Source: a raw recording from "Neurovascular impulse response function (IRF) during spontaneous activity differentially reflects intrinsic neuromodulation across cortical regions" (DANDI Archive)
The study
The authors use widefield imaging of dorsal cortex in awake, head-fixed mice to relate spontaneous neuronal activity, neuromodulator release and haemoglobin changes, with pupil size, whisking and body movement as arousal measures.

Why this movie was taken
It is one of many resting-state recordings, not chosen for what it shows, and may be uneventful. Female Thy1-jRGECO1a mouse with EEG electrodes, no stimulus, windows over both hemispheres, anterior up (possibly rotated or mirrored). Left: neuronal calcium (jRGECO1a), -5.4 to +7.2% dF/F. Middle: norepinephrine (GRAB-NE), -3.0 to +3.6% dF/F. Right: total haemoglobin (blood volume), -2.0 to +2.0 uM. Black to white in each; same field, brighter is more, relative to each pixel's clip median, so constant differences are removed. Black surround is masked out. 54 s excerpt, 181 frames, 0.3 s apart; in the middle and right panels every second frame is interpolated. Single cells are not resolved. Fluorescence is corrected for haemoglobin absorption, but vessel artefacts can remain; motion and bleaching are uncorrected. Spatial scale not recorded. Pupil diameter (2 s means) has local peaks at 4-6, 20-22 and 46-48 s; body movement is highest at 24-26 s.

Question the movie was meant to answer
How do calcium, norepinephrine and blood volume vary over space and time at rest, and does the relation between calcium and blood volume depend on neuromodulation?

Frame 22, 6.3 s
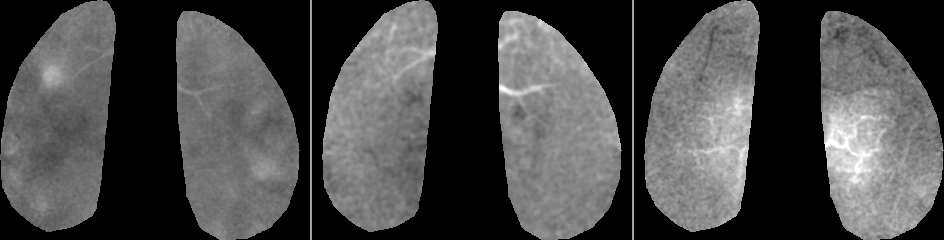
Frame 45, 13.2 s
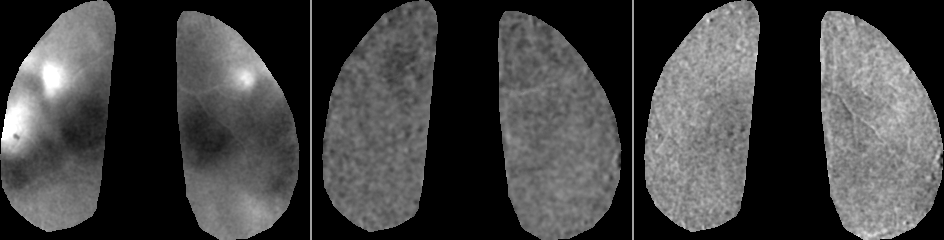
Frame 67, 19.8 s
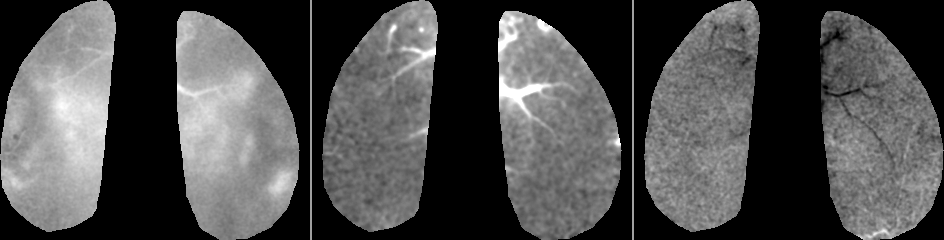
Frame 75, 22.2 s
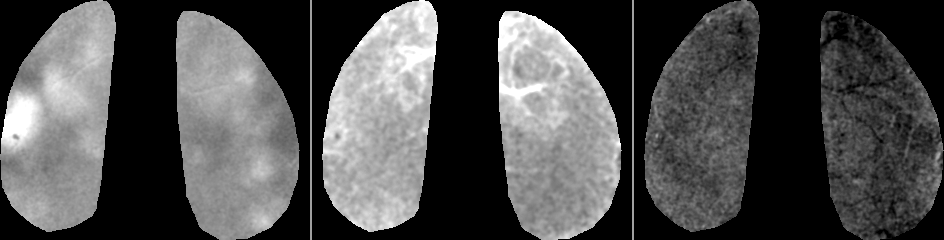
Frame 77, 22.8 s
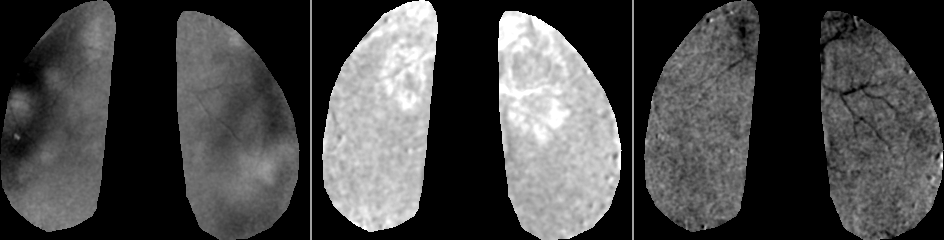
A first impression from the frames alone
GRAB-NE islands and vessels can move in opposite directions, so the islands may separate sensor signal from haemoglobin residue. The same frontomedial islands and loops show larger rises (22.2-23.1, 27.6, 48.3 s) and larger falls (6.0, 15.3, 29.1, 37.2, 40.8, 46.2 s) than surrounding cortex. They do not simply copy the vessels: at 27.6 and 49.2 s islands are bright while nearby vessels are dark, and at 6.0 and 46.2 s islands are dark while nearby vessels are bright. Haemoglobin absorption scales all emitted light, so expression level alone should not enlarge that artefact in dF/F. If islands are places where sensor outweighs autofluorescence, island minus surround should cancel shared absorption and keep a sensor-specific signal. The notes treated the islands only as fixed gain, not as this internal control. The difference could still contain non-norepinephrine sensor effects such as pH, or differences in local capillary blood.

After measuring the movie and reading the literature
Bright sensor islands largely track blood volume
In one mouse (2 of 2 recordings), fixed patches of frontal cortex give larger norepinephrine-sensor swings than nearby tissue and sometimes move opposite to large vessels, but their excess follows blood volume without measurable delay, so it is not shown to be a blood-free norepinephrine signal.

The tests that would settle this (a mutant-sensor mouse with the same islands, static green image, separate oxy- and deoxyhaemoglobin, receptor blockade) could not be run. What follows is seen in one mouse, with five comparison movies.

Frontomedial cortex carries fixed patches and loops where the corrected GRAB-NE signal swings about 1.5 times as far as in nearby tissue, up and down, in 2 of 2 runs (map r 0.96, no shift). Similar loops are visible in 3 of 3 movies of two other sensor mice. Of four times named for opposite vessel and island signs, two are clear in both hemispheres, one is modest, one holds on the left only; over the clip the opposition is no more frequent than chance. The observation stands, as moments and not as a rule.

The proposed use is not supported. If subtraction removed shared absorption, the difference should be less related to blood than the surround is. With masks chosen on the other run and without haemoglobin, it is more related: -0.78 and -0.79 against about -0.50, and distant haemoglobin gives nearly the same with the earlier mask. In this mouse the peak is at zero lag, with haemoglobin leaning first, whereas constriction by norepinephrine should follow the sensor (inference). The signal also tracks pupil less well than the plain surround.

The mutant mouse lacks the frontal rings, but its high-gain tissue keeps gain 1.23-1.30 after haemoglobin is fitted, with a blood correlation near -0.48, and a region chosen by blood coupling differs from its neighbour by a signal following haemoglobin at +0.95 in held-out data. So neither feature requires norepinephrine. It is one animal.

Several results go the other way. One of two movies of Thy1_302 has the opposite sign (+0.47). The lag lean is mixed in Thy1_301 and reversed in the mutant. The surround predicts the difference about as well as blood does, and at 27.6 and 49.2 s blood predicts little of it. The fit can be rewritten as a shared over-correction that cancels, as the first reader proposed; this needs 1.17-1.27% per uM, well above the mutant's range (99% of pixels below 0.43), so it is strained but not excluded.

The favoured cause, at about 65%, is uneven haemoglobin correction plus fixed gain: the group's published method uses assumed pathlengths. Why the edges form rings is unknown. Sampling single frames at 0.6 s may alias fast pulsation, and the correction uses the same haemoglobin signal, so part of the relation may come from processing.

Uneven blood contamination of GFP and GRAB-NE imaging is already in print (PMC12119086, opened). The source paper was not found. The message is a caution: do not use these islands as an internal control without static images and matched mutant data.

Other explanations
A. The first reader's: shared absorption cancels and D is sensor signal, anticorrelated with blood through real vasoconstriction. For: algebra above; haemoglobin-removed D correlates with pupil at 0.51 and 0.50 at zero lag. Against: zero lag, haemoglobin leaning first in this mouse; the required shared residue exceeds the mutant's range; similar gain in the mutant; a cleaner signal should track pupil better, but raw D does worse than plain surround (0.16 vs 0.48; 0.41 vs 0.69) and D with surround removed has no positive relation. About 17%.
B. Pure fixed gain without a blood term. Against: haemoglobin lifts R2 of D from 0.71 to 0.92 and 0.64 to 0.91. 3%.
C. More local blood in the islands. Against: island haemoglobin is 1.05-1.06 times surround. Deeper capillaries cannot be excluded. 6%.
D. Motion at an expression edge. Against: ring changes sign as a whole, hemispheres agree at 0.96, no shift between runs. 2%.
E. pH, flavoprotein or other blood-flow-linked fluorescence: not separable. 7%.

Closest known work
PMC12119086 (opened, passages read) is nearest: haemodynamic occlusion of GFP and GRAB signals varies over dorsal cortex and depth, and widefield GRAB-NE1m responses resemble GFP. Same: uneven blood-related signal of sensor size. Left as new: only the fixed frontal rings in these mice, and the test showing that their difference from surround keeps a blood relation in already corrected maps.
PMC11177117 (opened, passages read): same group's system, assumed pathlengths, cortex-wide sensor from neonatal transverse-sinus AAV. Differs: acetylcholine sensor, no map of this kind in the passages.
PMC11134306 (not opened): cellular-scale prefrontal norepinephrine heterogeneity.
PMC5759369 (not opened): flavoprotein fluorescence corrected for blood flow.

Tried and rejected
First island mask failed through a coding error (no surround pixels); rebuilt. That mask comes from rec_16137904, so its numbers for that run are circular; swapped masks replace them. Masks chosen by haemoglobin loading are partly circular and not relied on; the mutant +0.95 is held out in time but its regions were chosen by haemoglobin coupling. Spatial ICA was plotted at an unusable scale. Calcium as driver of D: zero-lag -0.03 and -0.14, though calcium precedes D by 1.8 s at 0.46 and 0.30, so a slower indirect link is not excluded. Pupil lags rest on 27 two-second bins.
Processing: the clip median, 0.8-1.5 px smoothing and 54 s excerpt cannot make a fixed island pattern shared by two runs. Taking single frames every 0.6 s with no filter shown can alias breathing or heartbeat into both channels, and lags below 0.6 s are unresolved. The authors' correction itself uses the haemoglobin signal, so shared processing could create part of the relation.

